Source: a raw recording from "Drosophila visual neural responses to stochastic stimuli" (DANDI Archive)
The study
The authors image neurons of the motion-detection circuit in the optic lobe of living fruit flies by two-photon microscopy during visual stimulation. They alter ion channel expression in single cell types to ask how the timing of excitatory and inhibitory inputs sets the speed tuning of motion detection.

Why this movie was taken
It is one recording of many, collected to compare responses of manipulated and control neurons; it was not chosen for what it shows. This female fly carries RNAi against the calcium channel cacophony in Tm3 (Tm3_ArcLD_CacRNAi); Tm3 neurons are excitatory medulla inputs to T4 cells. One grey panel shows fluorescence of the voltage indicator ArcLight, which dims slightly on depolarisation (excitation 930 nm). The clip covers raw frames 1597-2376 of 8498, averaged in fours to 195 frames over 59.69 s, using the stated 13 Hz rate (the series header's 3 Hz is taken to be an error). Clip time starts at 0 s; the stimulus shown is not stored. Averaging and 1 px smoothing limit fast detail, and voltage signals may be too small to see. Frames appear already motion-corrected, which can leave black margins and jumps; bleaching is uncorrected. Horizontal stripes or uniform flicker are probably stray stimulus light. Contrast is fixed; scale is not recorded; orientation may be rotated or mirrored.

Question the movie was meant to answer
Does ArcLight fluorescence in these Tm3 neurons change over the minute, and if so, where and with what time course?

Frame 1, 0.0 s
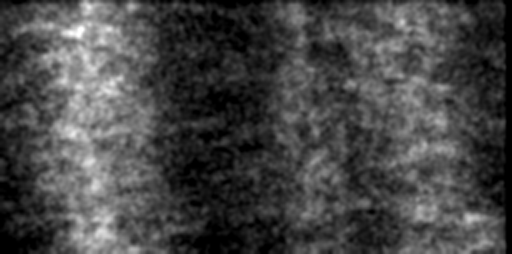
Tm3 neurons are columnar cells that carry light-increment (ON) signals through the fly's medulla. In other work, L1 terminals release less glutamate when light rises, and Tm3 depolarises. That sign inversion needs the glutamate-gated chloride channel GluClα, but GABAergic inhibition also contributes, so L1 is not the only cause (PMC6845231). Tm3 then excites T4 dendrites in the innermost medulla with acetylcholine, alongside other inputs whose relative timing sets T4's speed tuning. Cacophony is the main presynaptic calcium channel and also contributes current, so knocking it down in Tm3 could alter both the shape of its voltage response and its transmitter release. ArcLight, in the membrane, reports only the voltage part, by dimming on depolarisation.

Here the Tm3 membranes are dense in layers. One strong band is separated by a nearly unlabelled gap from a fainter, narrow band and a broader one beyond it. This fits arbors of many neighbouring columns aligned in strata, joined across the gap by thin neurites that one average barely shows. The single band is probably the inner medulla output layer and the others the outer input layers, but orientation is unknown.

Brightness here mostly reflects how much indicator-bearing membrane lies in each layer. The fine speckle is largely photon noise, so one frame cannot reveal membrane potential; it only sets the baseline.

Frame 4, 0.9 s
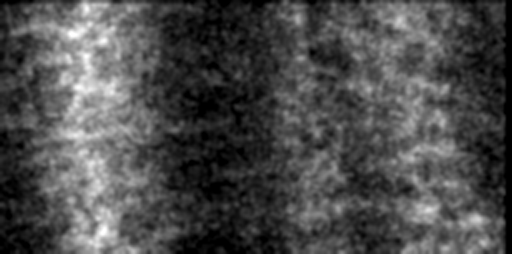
The Tm3 neurons brighten together over this first second. The strong band and both fainter bands each gain about 7% between 0.0 and 0.9 s, most of it by 0.6 s. ArcLight brightens when membrane repolarises, so this may be the end of a depolarisation that began before the clip. One rise seen in four averages is weak evidence, and a small shift of the tissue could add to it. In a single average the change is hard to see, because the photon grain within each band varies far more than 7%.

If it is voltage, neurons of many columns changed at once, since all three layers rise by a similar fraction. Responses that differ from column to column could still be hidden.

What persists is anatomy. A bright spot in the strong band, several clumps along the broad band and a dark pocket between the two fainter bands all keep their places. The clumps are probably varicosities or overlapping branches rich in membrane, and the pocket is probably filled by unlabelled neurites of other cell types. So the coarser texture is real Tm3 arbor structure, beneath the photon noise.

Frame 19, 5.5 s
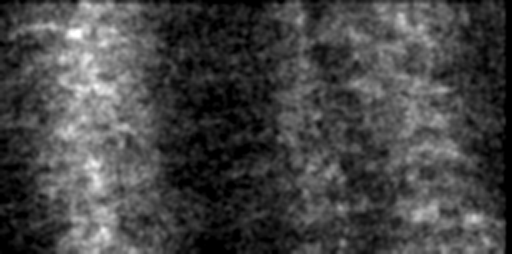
The Tm3 neurons hold a raised fluorescence until about 4.9 s and then dim in all three layers at once. The two fainter bands stay near one level from 0.9 s, then lose about 7% across the last two averages, and the strong band falls by about 6%. Because ArcLight dims on depolarisation, this looks like the start of a depolarisation shared across columns, perhaps triggered by a change in the visual stimulus. With only its first moments in view, a brief fluctuation cannot be excluded. The bright spot in the strong band keeps its place throughout, so the arbor has not moved out of view.

One structure is now clearer: a thin neurite repeatedly runs from that spot out of the strong band, on the side away from the gap. In other work, Tm cell axons leave the medulla through the chiasm for the lobula (PMC6797552), so this is probably an axon leaving the output layer. That modestly supports the proposed layer assignment, although a fibre to a cell body would look similar if the orientation were reversed.

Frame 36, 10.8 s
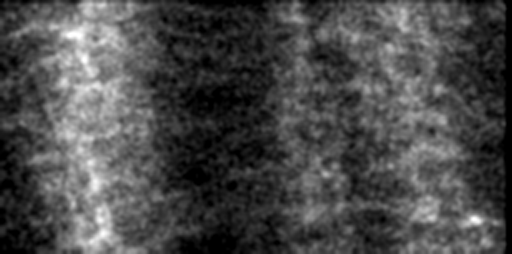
The Tm3 neurons stay dimmed for about five seconds and then recover, which fits a sustained depolarisation followed by repolarisation. All three layers reach their lowest level at about 6.5 s, roughly 9% below their earlier level in the strong band and 11% below it in the fainter bands. They regain part of that by 8 s, hold an intermediate level, and step back up at 10.5 s. The early trough with partial recovery resembles a response that peaks and then adapts while its cause continues. Light is the likely cause, because Tm3 voltage follows luminance in other recordings (PMC8891015), but the stimulus is not stored.

The finer arbor texture at 10.8 s comes with this brighter membrane, so no change of depth is needed to explain it.

Labelled membrane in the broad band outlines a dimmer core at about 8.0 and 10.8 s, perhaps Tm3 branches wrapping unlabelled neurites of a column. At that band's far edge, a persistent bright varicosity carries a short process pointing away from the gap. In other work, Tm cell bodies lie beyond the outer medulla (PMC6797552), so this could be a cell-body fibre, which fits the proposed layer order without settling it.

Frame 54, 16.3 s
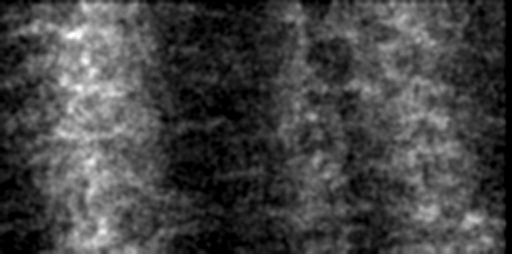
The Tm3 neurons hold a bright, presumably repolarised level until about 15.4 s, then dim again in all layers. By 16.3 s the strong band has lost about 8% and the fainter bands about 6-7% of their level. The decline starts about ten seconds after the one near 5.5 s, and the bright period between them lasted about five seconds. Such regular alternation suggests membrane potential following a timed stimulus, although two cycles do not prove it. A dip at 14.2 s lasts only one average and could be noise or a brief response.

The connection between layers is now clearer. Thin, faint processes cross part of the gap, one visible at 14.5 s and two at 16.3 s, running roughly perpendicular to the layers. They are probably Tm3 axons linking the outer arbors to the terminals. Their little membrane per unit volume would explain why the gap is so dark.

Within the strong band, brighter strands repeatedly run across the layer at two levels, with more diffuse label between them. This may reflect terminals of neighbouring columns, although their spacing cannot be checked without a scale.

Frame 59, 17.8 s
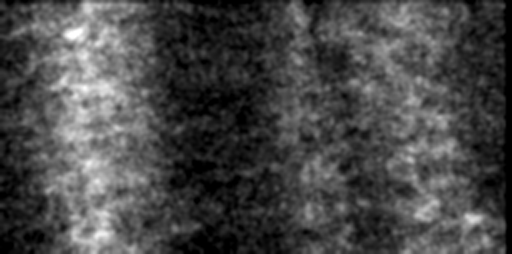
The Tm3 neurons remain dimmed between 16.3 and 17.8 s, as if still depolarised, but they begin to relax. The fainter bands stay near their low level until about 17.5 s and regain roughly 3-4% by 17.8 s, while the strong band recovers more in that last average. A partial recovery also came in the second or two after the dimming near 6 s. It is probably adaptation of the visual input or of Tm3's own voltage response, although the strong band's larger step rests on one average and may be partly noise.

The brighter labelled strands in the strong band recur at the same two levels while their fine grain changes, which supports real arbor structure, probably membrane-rich terminal branches. The bright spot beside the band's outer edge and the varicosity at the far edge of the broad band also stay in place.

The two gap processes seen at 16.3 s are not clear at 17.8 s. Neurites this thin sit near the noise limit and lose contrast when their membrane dims, so they need not have moved or gone.

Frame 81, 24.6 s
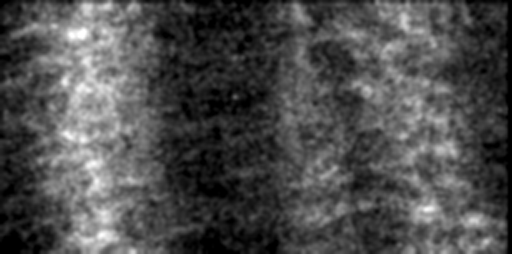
The Tm3 neurons stay near their dimmed level until 20.3 s, then brighten in every layer within about a third of a second, as expected if the whole population repolarised together. The step at 20.6 s is about 5%. The two fainter bands then climb further, reaching about 9% above the 20.3 s level by 24.6 s, and the strong band about 6%. The dim period again lasted about five seconds. A depth change would not be expected to keep such even intervals, so a stimulus alternating every five seconds or so is the likelier driver.

Thin neurites cross the gap in the same places: a slightly oblique one runs from the narrow band at 21.2 and 22.5 s, and a second recurs beside the strong band, including at 24.6 s. Their slant and repeated positions fit Tm3 axons better than stimulus-light stripes along the scan lines.

By 24.6 s another process bridges the two fainter bands, consistent with a main neurite linking outer arbors. In the strong band, membrane between the two strand levels loosely outlines a dimmer core from 22.5 s onward, possibly terminal branches around unlabelled partners.

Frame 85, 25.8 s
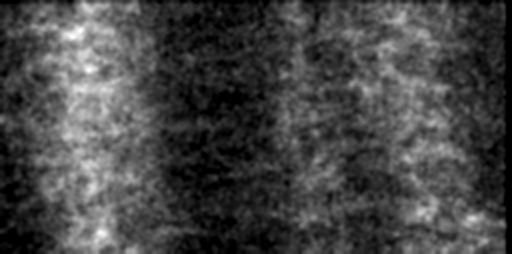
The Tm3 neurons dim abruptly at 25.8 s, after holding their brightest level so far. Between the last two averages the strong and broad bands lose about 8% and the narrow band about 10%, all at once. This is the third such fall, again about ten seconds after the one before, so it probably marks another depolarisation tied to the stimulus. That all layers begin to dim within the same 0.3 s average fits a voltage change spreading through whole cells, which this frame rate cannot follow from input to output layer.

Before the fall, the dimmer core outlined in the strong band and the thin neurite leaving the bright spot look distinct at 24.6 s, weaker at 25.2 s and distinct again at 25.5 s. They return in the same places, so they are real arbor, and their flicker is mostly photon noise. At 25.8 s they look softer because the membrane itself is dimmer, which lowers their contrast.

The slanted process beside the strong band recurs through 25.8 s, strengthening its reading as a neurite, while the bridge between the fainter bands is now indistinct.

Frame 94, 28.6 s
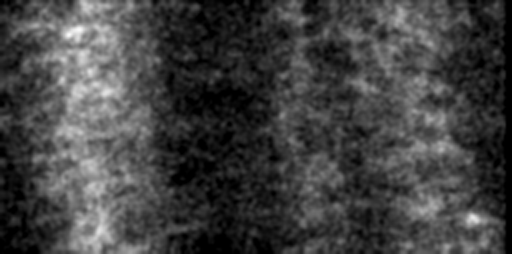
The Tm3 neurons settle into a deep dimming, consistent with a depolarisation that holds for at least these three seconds. By 26.8 s the strong band has lost about 11% and the fainter bands about 15% of their brightness just before the fall, and they remain near that level to 28.6 s. The outer layers dim by the larger fraction. Drift in laser power would lower every layer by the same fraction, so it cannot be the whole cause. Instead, the outer arbors may undergo the larger voltage swing, or unresponsive background may dilute the signal in the strong band. ArcLight also senses pH (PMC4603945), so acidification during activity could add a little.

In the broad band, labelled membrane rings a dimmer core most distinctly at 26.5 s, then less clearly. Dimmer membrane and photon noise together explain that, since the ring keeps its place. The core is probably a bundle of unlabelled neurites surrounded by Tm3 branches.

The neurite leaving the bright spot in the strong band stays traceable through most of this interval, and the slanted process beside that band is visible again at 28.6 s. Both are probably axons, though their direction remains unproven.

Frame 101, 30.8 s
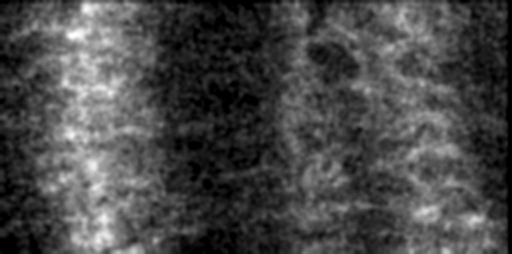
The Tm3 neurons stay dim until 30.5 s and then brighten by about 8% in every layer at 30.8 s, consistent with repolarisation of the whole population. The dim period again lasted about five seconds. Arbor edges, thin fibres and the dark pocket look clearer at 30.8 s in all layers at once, which follows simply from brighter membrane standing further above the noise, with no need for a change of depth. The return takes no more than one 0.3 s average, so whatever ends the depolarisation acts on many columns together.

The wiring is clearer too. A thin, slanted neurite crosses the gap toward the narrow band at 28.9, 30.5 and 30.8 s in the same place, probably a Tm3 axon. A process also bridges the two fainter bands again at 30.8 s, supporting the connection that was indistinct at 25.8 s. The pocket has a smooth, rounded margin of labelled membrane in that average, so a single large unlabelled process or a trachea is as plausible as a neurite bundle.

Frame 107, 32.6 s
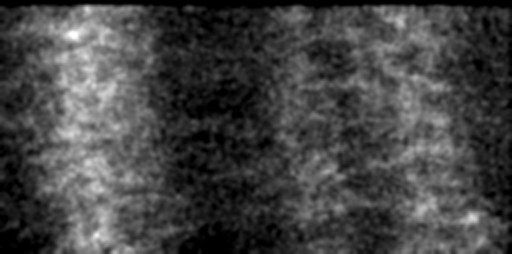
The Tm3 neurons hold their brighter, presumably repolarised level from 30.8 to 32.3 s. Only the last average falls, by about 4% in the strong band and 3% in the fainter bands, and it comes too soon to belong to the ten-second alternation seen so far.

Tissue movement explains that average better: the motion-correction margin shifts at about 32.0-32.6 s, so the brain moved relative to the scan. At 32.6 s the narrow band's fine branches lose far more contrast than its brightness does, unlike the dimmings at the end of each bright period, when texture and brightness fall together. Correction restores sideways position but not depth, so residual movement could blur fine arbors. The fly's muscles or gut may be driving it, though neither is visible.

Labelled membrane rings the broad-band core clearly through 31.4 s, then only in fragments. The pocket stays dim but its smooth margin is lost, so that outline is weak evidence for a trachea or single large process. The slanted gap neurite returns faintly at 32.3 s, after the shift, supporting a real, probably axonal, fibre.

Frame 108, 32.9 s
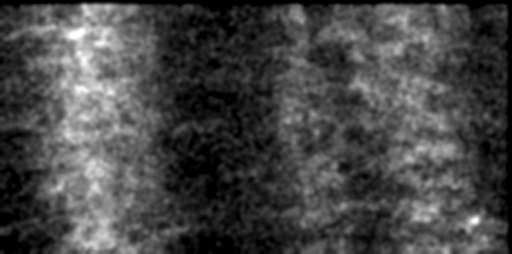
The Tm3 neurons show no lasting voltage response in this 0.3 s step. Their arbors come back into sharper view after the softening at 32.6 s: strands in the strong band and clumps in the broad band regain contrast, and the varicosity at the broad band's far edge becomes compact again. Repolarisation would brighten ArcLight by a few percent but would not redraw fine branches in several layers. The tissue has more likely settled or returned closer to its earlier depth, with photon noise adding to the difference.

The neurite from the bright spot is again continuous away from the gap, so its loss was one of visibility, not signalling. This fits an axon continuing toward the lobula, though the direction is still unproven. The slanted process beside the strong band also persists. A short curved streak in the gap is newly apparent, but from one average it could be a neurite fragment or noise.

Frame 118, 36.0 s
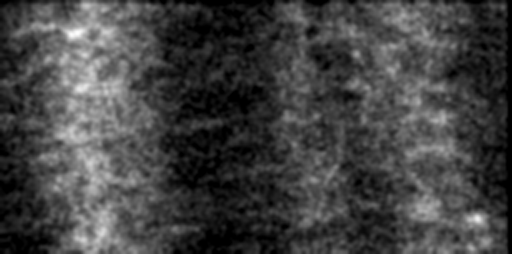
The Tm3 neurons brighten slowly, then dim sharply. From 32.9 s the fainter bands rise to about 7-8% above their clip average by 34.8 s. Between 35.4 and 36.0 s they lose about 11-12%, and the strong band about 10%, in two averages. This fall again comes about ten seconds after the previous one, as expected from a population depolarised by a repeating stimulus. The slow rise before it may be continued repolarisation, or recovery of the indicator and the visual input.

Terminal strands in the strong band are crisp at 35.4 s and soft at 36.0 s, but their contrast falls roughly in step with the membrane's brightness, so the softening does not require a change of depth.

The short gap streak first noticed at 32.9 s recurs near the same place at 35.4 and 36.0 s, now straighter, so it is more likely a neurite fragment, probably axonal, than noise. A thin process also bridges the two fainter bands at 33.8 s, ending at a membrane-rich clump, and fades by 36.0 s as the membrane dims. This supports labelled neurites linking the outer arbors.

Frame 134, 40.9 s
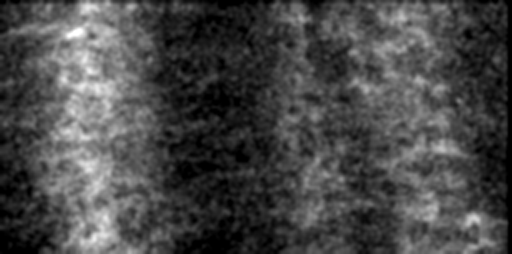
The Tm3 neurons stay dimmed from 36.0 to 40.6 s and brighten again at 40.9 s, the clearest sustained response so far. All layers reach their lowest level within about a second, near 36.6 s, some 12% below the level at 35.4 s in the strong band and 15-16% below it in the fainter bands. They recover only slightly before stepping back toward baseline at 40.9 s. Depolarisation lasting about five seconds is the best explanation. A depth excursion would blur fine branches more than it dimmed them, yet arbor contrast falls only in proportion to brightness and the branches keep their places. So the strong band's diffuse look through 39.4 s, and the broken outline of the neurite from the bright spot, are what dimmer membrane looks like in photon noise.

As the terminals brighten, they again enclose a dimmer core between the two strand levels, supporting it as recurring anatomy. The varicosity at the broad band's far edge looks hooked around a dark centre at 40.9 s, but in one average only, so noise is likely. The slanted process beside the strong band returns at 38.5 and 40.0 s.

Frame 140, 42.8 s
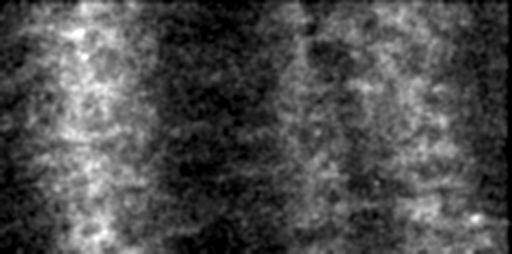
The Tm3 neurons keep brightening after the return at 40.9 s. By 42.8 s the strong band has gained about 5% and the two fainter bands about 8-9%, among the highest levels so far. The membrane is therefore probably still repolarising, or the visual input recovering, for about two seconds after the abrupt step. The strong band's two strand levels remain traceable, so the rise is not a sudden gain of focus. It is shared across the layers, and responses out of step between columns could be hidden beneath it.

The outer arbors give the clearest new anatomy. A thin, curved process joins the narrow band to a membrane-rich clump in the broad band at 41.2 s, and returns more faintly at 41.8 and 42.5 s near the same place. It is probably a main Tm3 neurite or branch linking the two input layers. The slanted process beside the strong band also recurs.

The varicosity at the broad band's far edge is compact from 41.5 s onward, so the hook at 40.9 s was probably noise, not its stable shape.

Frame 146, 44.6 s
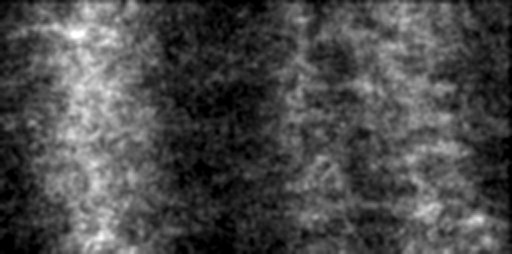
The Tm3 neurons remain in a bright, presumably repolarised state from 42.8 to 44.6 s, with a small decline of about 4-5% from its peak. No layer makes the sharp shared fall that marked earlier depolarisations. The strong band's strands stand out at 44.3 s and turn diffuse at 44.6 s, losing more contrast than brightness. The neurite from the bright spot stays distinct in that average, so a uniform depth shift does not fully explain the softening; photon noise or uneven tissue movement probably contributes. A local depolarisation of a few percent would not normally erase strand contrast.

The wiring becomes somewhat clearer. At 44.3 s a thin process in the gap nearly lines up with the lower strand of the strong band, and similar streaks lie near that level at 42.8 and 43.1 s. This could be an axon entering its terminal, although continuity is not resolved. Another process slants from the narrow band into the gap at 44.0 s, while a bridge between the fainter bands persists through 44.6 s, supporting Tm3 neurites linking the layers.

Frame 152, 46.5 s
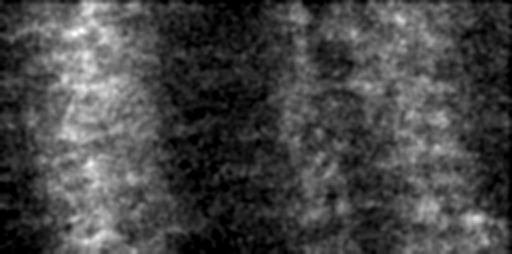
The Tm3 neurons begin another shared dimming at 46.2 s. The two fainter bands hold near 44.6 s levels until 45.8 s, then by 46.5 s the narrow band has lost about 6% and the broad band about 5%, while the strong band is down about 3%. It starts about ten seconds after the fall near 36 s, so the population is probably depolarising on the same schedule. The strong band had already drifted down over the preceding seconds, which makes its step less distinct.

Terminal strands, diffuse at 44.6 s, re-emerge by 45.5 s and remain traceable though softer from 46.2 s, as expected when their membrane dims.

The terminal's link to its axon gains some support. The lower strand slants toward the gap at 45.5, 46.2 and 46.5 s, and a process with a similar slant lies just beyond the band near that level at 45.2, 45.8 and 46.5 s. This fits an axon entering its terminal, although a continuous join is still unresolved.

At 46.5 s an oblique membrane edge joins the two strand levels on the side away from the gap, perhaps the outline of one terminal. The bridge between the fainter bands is clear at 45.8 s, then fades.

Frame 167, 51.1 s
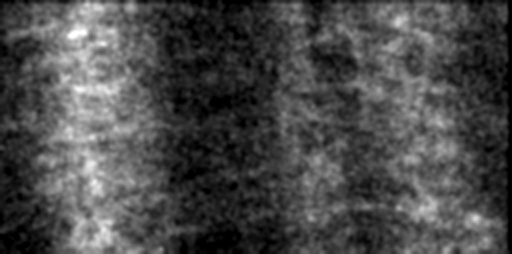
The Tm3 neurons complete another cycle of dimming and recovery between 46.5 and 51.1 s. The fainter bands reach about 92-94% of their clip average between 47.1 and 48.0 s, relax to about 99% by 50.5 s, and step up to about 103-104% at 51.1 s. The strong band follows with a smaller swing. This fits a depolarisation that peaks early, partly adapts over about five seconds, and ends quickly. Terminal strands look diffuse around 48.6 s and crisp in the upper level at 51.1 s, while the ring around the broad band's dimmer core and the pocket also stand out again. Visibility rises with membrane brightness, so voltage and photon noise suffice.

The oblique membrane edge joining the two strand levels reappears at 50.5 s in the same place. That strengthens it as arbor structure, possibly the outline of one terminal, although it fades again by 51.1 s. A slanted process recurs in the gap at 47.4, 49.5 and 50.5 s, probably an axon. By 51.1 s a thin, curved process bridges the two fainter bands and reaches a membrane-rich clump, further evidence that Tm3 neurites link the presumed input layers.

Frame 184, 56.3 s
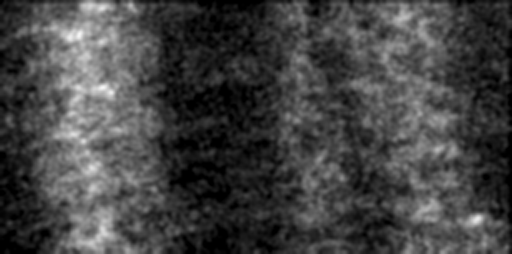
The Tm3 neurons hold their bright state from 51.1 to 55.7 s and then dim in all layers. By 56.3 s the strong band has lost about 8%, and the narrow and broad bands about 9-10%, relative to 55.7 s. The fall again comes about ten seconds after the one before, so a repeating, probably visual, drive remains the simplest cause.

Motion-correction margins also shift during the bright period, most clearly at 54.5-55.1 s, so the brain was moving; the strong band's strands lose contrast sharply at 55.1 s without a matching loss of brightness. That blur is separate from the later dimming. A membrane-rich clump in the strong band is brightest at 52.0 s, splits into two spots by 54.5 s and is softer at 56.3 s, changes of shape that fit movement and photon noise better than membrane potential.

The upper terminal strand and the oblique edge linking the two levels are visible again at 56.3 s, strengthening them as arbor structure. The process bridging the fainter bands is clear through 53.5 s. The varicosity at the broad band's far edge seems to arch around a dark centre at 52.9 s, but it is compact in neighbouring averages, so noise is likely.

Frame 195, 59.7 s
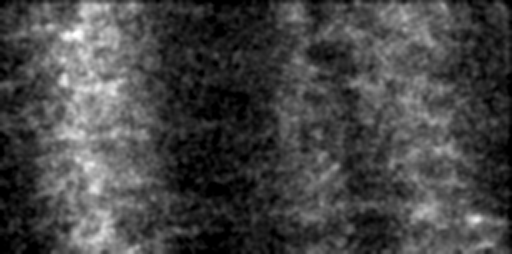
The Tm3 neurons end the minute dimmed, in what is probably their sixth shared depolarisation. The fainter bands reach about 90-92% of their clip average at 57.8 s, and all layers have relaxed to about 96-98% by 59.7 s. Terminal strands blur at 56.9 and 57.8 s and return by 59.1 s, partly because dimmer membrane stands less far above photon noise.

A dim cleft lies just beyond the lower strand, sharpest at 57.5 s and weaker at 59.1 and 59.7 s, possibly a boundary between neighbouring terminals. The varicosity at the broad band's far edge loops around a dark centre at 59.1 s, again in one average only, so it is probably a compact swelling seen through noise.

Across the clip, then, every layer alternates between about five bright and five dim seconds, with falls near 5.5, 15.7, 25.8, 36.0, 46.2 and 56.3 s. Separate from this cycle, fluorescence drifts down only about 2% over the minute, so bleaching is slight. Faster, smaller or asynchronous responses remain possible; finding them would need traces aligned to the stimulus. This cannot show what losing cacophony does, without control flies shown the same stimulus.

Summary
Tm3 neurons carry light-increment signals from the outer medulla to T4 dendrites in the inner medulla. In other work, light reduces glutamate release from L1, and Tm3 depolarises through glutamatergic and GABAergic mechanisms (PMC6845231) and releases acetylcholine. Cacophony supports that release, while ArcLight reports only membrane voltage.

Here Tm3 arbors form a strong band, probably the output layer, and two fainter bands, probably input layers, across a sparsely labelled gap. Thin neurites cross the gap and bridge the fainter bands in the same places all through the clip, probably linking inputs to terminals, though single averages show them only intermittently.

The main event is a regular alternation of ArcLight fluorescence. All layers dim together near 5.5, 15.7, 25.8, 36.0, 46.2 and 56.3 s, stay dim for about five seconds and brighten again. This is probably shared depolarisation of the Tm3 population, timed by the stimulus. Arbors look soft when dim and crisp when bright because their contrast falls with the membrane signal; the branches keep their places. Movement of the brain is a separate, brief event, at about 32.0-32.6 and 54.5-55.1 s.

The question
Yes. Fluorescence alternates with a period of about 10.2 s, roughly half bright and half dim. Averaged over the clip, the dim half is about 8% lower in each of the two fainter bands and about 5% lower in the strong band. The change occurs at every level along each layer in view, so it is shared across columns. It is weaker at the strong band's margins (about 3%) than in its core (about 6%).

The fall takes up to about a second. The fainter bands are about 9-10% down at one to two seconds, relax to about 7-8% by the end of the dim half, and recover most of the way within about 0.3 s before climbing slowly further. Apart from this cycle, fluorescence drifts down about 2% over the minute.

Voltage is the best explanation. A laser change would affect all layers by the same fraction, stray light would add equally to the gap, and defocus would erase texture faster than brightness; none fits. Another recording that appears to show the same field also has a roughly ten-second alternation in its last 23 s. Slow pH effects on ArcLight could contribute. The stimulus is not stored, so calling the dim halves light-on is an inference from Tm3 voltage rising with luminance elsewhere (PMC8891015). The three control recordings checked show no clear ten-second cycle, but their stimulus is unknown too, so the movie says nothing about the effect of losing cacophony.

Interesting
The presumed input layers dim by a larger fraction than the presumed terminals. Voltage may shrink along the axon, or unresponsive label may dilute the strong band. I am confident of the difference but not of its cause. Sparse labelling of single Tm3 cells, with background subtracted, would test it.

The response persists for the whole dim half, although it relaxes. In other work, Tm3 calcium responses to five-second flashes are transient (PMC6845231). Voltage may simply outlast calcium, or losing cacophony may prolong it; I cannot tell. Voltage and calcium imaging in control and knockdown flies with the same flashes would separate these.

Labelled membrane encloses dimmer cores in the strong and broad bands, in the same places throughout. These could be Tm3 branches surrounding unlabelled partners, perhaps T4 dendrites in the strong band. I am confident of the rings, but not of their contents. Two-colour labelling with T4, or expansion microscopy, would test this.

